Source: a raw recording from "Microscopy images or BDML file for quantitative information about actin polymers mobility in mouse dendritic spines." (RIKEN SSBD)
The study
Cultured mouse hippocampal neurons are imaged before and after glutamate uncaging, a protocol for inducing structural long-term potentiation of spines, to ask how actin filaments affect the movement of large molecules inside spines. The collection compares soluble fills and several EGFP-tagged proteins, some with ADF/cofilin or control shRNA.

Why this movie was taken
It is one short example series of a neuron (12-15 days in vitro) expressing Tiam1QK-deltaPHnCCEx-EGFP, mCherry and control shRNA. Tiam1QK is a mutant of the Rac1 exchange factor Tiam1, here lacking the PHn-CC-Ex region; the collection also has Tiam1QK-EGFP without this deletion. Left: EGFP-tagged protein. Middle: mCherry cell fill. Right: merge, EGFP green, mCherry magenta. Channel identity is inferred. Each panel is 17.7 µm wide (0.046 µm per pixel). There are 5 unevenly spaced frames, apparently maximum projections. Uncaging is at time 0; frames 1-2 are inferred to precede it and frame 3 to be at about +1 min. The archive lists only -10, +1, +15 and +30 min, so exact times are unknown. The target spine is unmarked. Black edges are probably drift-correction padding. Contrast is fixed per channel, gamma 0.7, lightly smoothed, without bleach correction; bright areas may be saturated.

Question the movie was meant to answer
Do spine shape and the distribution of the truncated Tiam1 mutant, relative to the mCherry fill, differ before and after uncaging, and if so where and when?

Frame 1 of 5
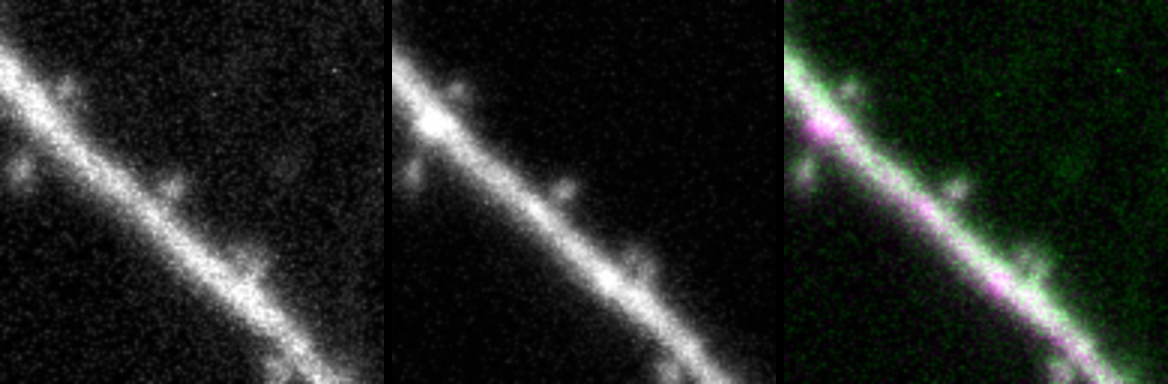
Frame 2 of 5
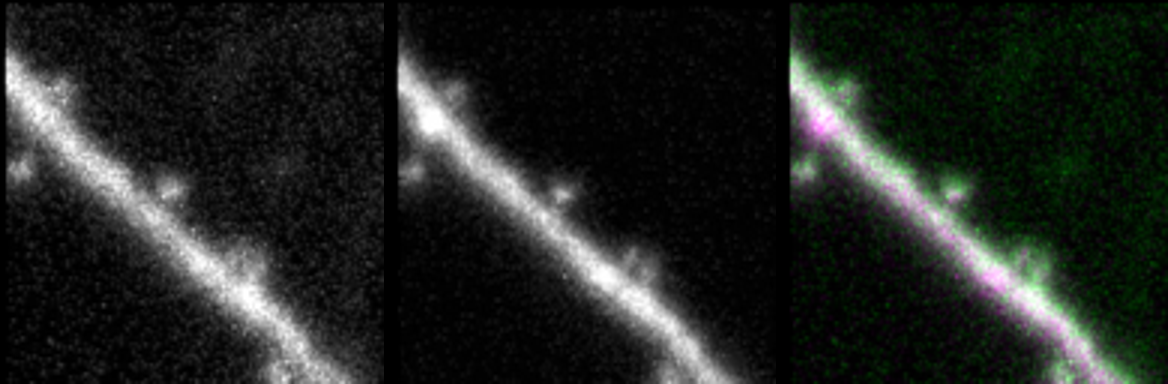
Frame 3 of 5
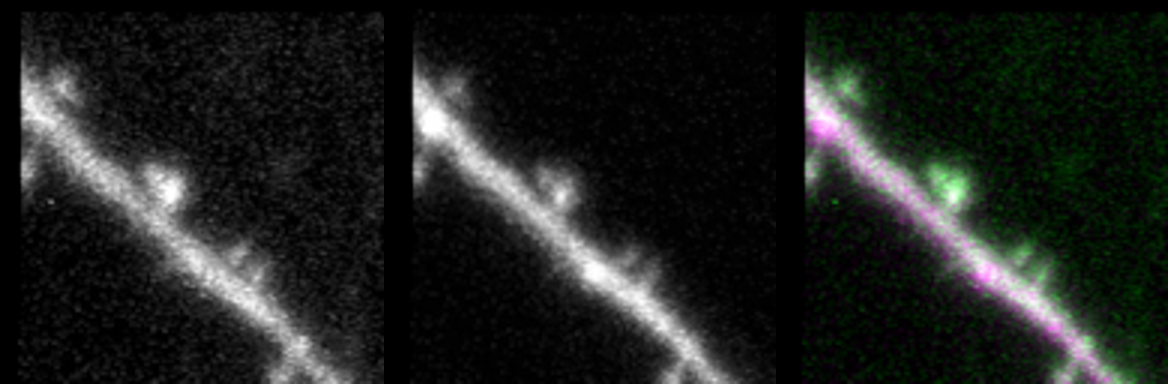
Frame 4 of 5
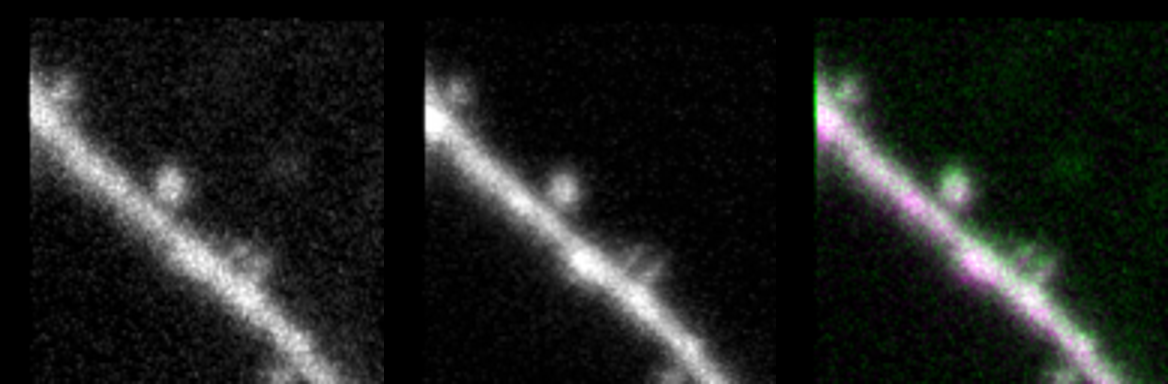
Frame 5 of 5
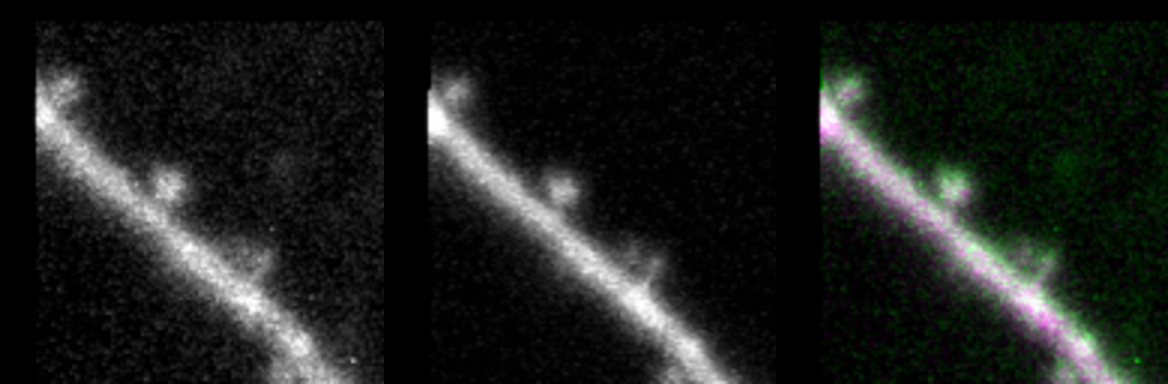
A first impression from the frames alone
Truncated Tiam1 is retained only briefly, then spreads with volume while the spine stays enlarged. Seen: in frame 3 the swollen head becomes brighter than the adjacent shaft in the Tiam1 channel, while in the mCherry fill the head stays dimmer than the shaft. The earlier measurements put the mutant-to-mCherry ratio about a quarter above baseline. By frame 4 the ratio is back at baseline, although about twice the baseline mCherry remains. Known: Rac1-driven actin assembly accompanies early spine expansion, and PHn-CC-Ex helps Tiam1 dock at membranes. Inference: a short-lived trap that does not need PHn-CC-Ex, either a CaMKII-type contact or a transiently dense actin meshwork, holds the protein during expansion and then releases it. Retention and lasting enlargement are therefore separable. The companion Tiam1QK-EGFP series reportedly shows a similar course, so the deletion may matter little here. This rests on one spine.

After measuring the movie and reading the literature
Truncated Tiam1 briefly concentrates in a growing spine
In one swollen dendritic spine, a shortened Tiam1 protein was enriched by roughly a quarter over the volume marker in the first picture after stimulation, and was back near its starting ratio in the next picture although the spine was still about twice its original size; whether Tiam1 itself is being held there is untested.

The deciding test is missing: no inert EGFP fill was available, so nothing here shows that the effect belongs to Tiam1. Specificity is also imperfect, since one of two unstimulated neighbours showed part of the rise (1.16).

Tiam1 activates Rac1, which drives actin assembly in potentiated spines. The question is whether a mutant lacking PHn-CC-Ex follows spine volume or gathers in the stimulated spine.

In the one enlarged spine of this movie, mCherry relative to shaft rose to 2.62 times baseline in frame 3, then 2.11 and 1.94; EGFP rose to 3.75, then 2.18 and 2.06. Head EGFP/mCherry went 1.00, 1.00, 1.26, 0.90, 1.01, or 1.43, 1.03, 1.06 after stimulation when divided by the shaft ratio. In frame 3 the head outshone the shaft in EGFP (1.47) but not mCherry (0.93).

Most artefacts fail. Clipping affects only EGFP and hides part of the rise. Window and offset changes leave 1.21-1.33, gamma changes 1.22-1.36, and at equal mCherry brightness the head is 1.45-1.62 against 0.91-1.07 elsewhere. The weak point is the dim baseline head: resampled background gives 0.95-1.59 for frame 3, although the fall from frame 3 to 4 is firm (1.40, range 1.24-1.59). Projection could mix shaft and head light, but head size alone does not explain a ratio back near baseline at twice the volume. Only five frames exist, so duration is unknown, and against the lower-right neighbour frame 5 is still 1.20.

The undeleted Tiam1QK movie shows a similar peak (1.47, then 1.08, 1.01), but its baseline drifts from 1.16 to 0.90 and its neighbour-referenced ratio stays at 1.24 and 1.14. The ADF/cofilin-knockdown movie shows no rise (0.98) with only 1.44-fold growth, a weak negative.

So a brief excess is seen in 2 of 2 clearly enlarging spines, one per construct, and does not need PHn-CC-Ex in the one tested. Retention is an inference; CaMKII contact, actin mesh and generic large-protein behaviour are untested. Loss from the head is seen, spreading is not.

The source paper was not found in ten searches. File names mark these series as its Figure 5A examples, so it very likely reports this; I could not verify that. The nearest paper opened, PMC5011767, shows cofilin confined to an uncaged, enlarging spine. What remains new is the protein, the brevity and the deletion. I score it a new case of a known kind. The deciding experiment is many spines with an inert EGFP or EGFP5 fill measured identically.

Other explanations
1. Generic behaviour of EGFP fusions or large proteins in an expanding spine, not Tiam1-specific: cannot be excluded; the missing test is an inert EGFP/EGFP5 fill.
2. Size, blur or projection artefact, about 10%. For: only enlarged spines show it strongly, and the slightly grown upper-left spine shows some. Against: ratio near baseline in frame 4 with mCherry still 2.1x; intensity-matched pixels.
3. Background or shaft-subtraction error or chance with one spine, about 10%. For: 4.5% of background draws erase the frame 3 rise. Against: the frame 3-to-4 fall survives every draw; disc measure agrees at 1.25.
4. Field-wide EGFP/mCherry change in frame 3, about 5%. For: upper-left neighbour 1.16. Against: shaft ratio falls in frame 3 (0.88) and lower-right spine is flat raw.
5. Fluorophore photophysics (pH, mCherry bleaching by the uncaging beam), about 8%. Against: mCherry rises 2.6x and should refill within seconds (inference). Not tested.
6. Saturation, gamma or channel offset, under 5%: clipping works the wrong way and the rise survives. Clipped black levels could not be tested.

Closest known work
Nearest opened: PMC5011767 (passages read), cofilin in uncaged spines. Same: an actin-related protein is confined to the stimulated spine during enlargement, with F-actin or a scaffold suggested as trap. Differs: cofilin, photoactivation, proposed to depend on phosphorylation. Left as new: Tiam1QK, the brief excess over volume, and its presence without PHn-CC-Ex, in one spine per construct.
PMC12658306 (passages read): cites the CaMKII-Tiam1 complex; transient Rac1 activation sustains enlargement. No Tiam1 distribution in the passages.
PMC10484527 (passages read): mentions stable CaMKII-Tiam1 association; no Tiam1 imaging in the passages.
PMC6123351 (passages read): review, including persistent cofilin accumulation.
PMC4281348 (Bosch 2014): tried, not in the open collection.
PMC10928477, PMC7688896, PMC8007616: checked for the source; nothing relevant or no match.

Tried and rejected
First-pass peak search put the two neighbour spines on the shaft edge, so those peak values were dropped; the sums were kept. The companion filopodium and the knockdown movie's thin spine vary too much (mCherry 0.4-3.6x) to serve as references. The mCherry constant-offset test was uninformative because the offset cancels. Hot edges in the ratio map follow residual misalignment and were not interpreted. My earlier wording that shaft EGFP bleached was dropped, as the change is not monotonic. My earlier claim that only the stimulated head changes was narrowed after the upper-left spine gave 1.16. Ten searches did not find the source paper.

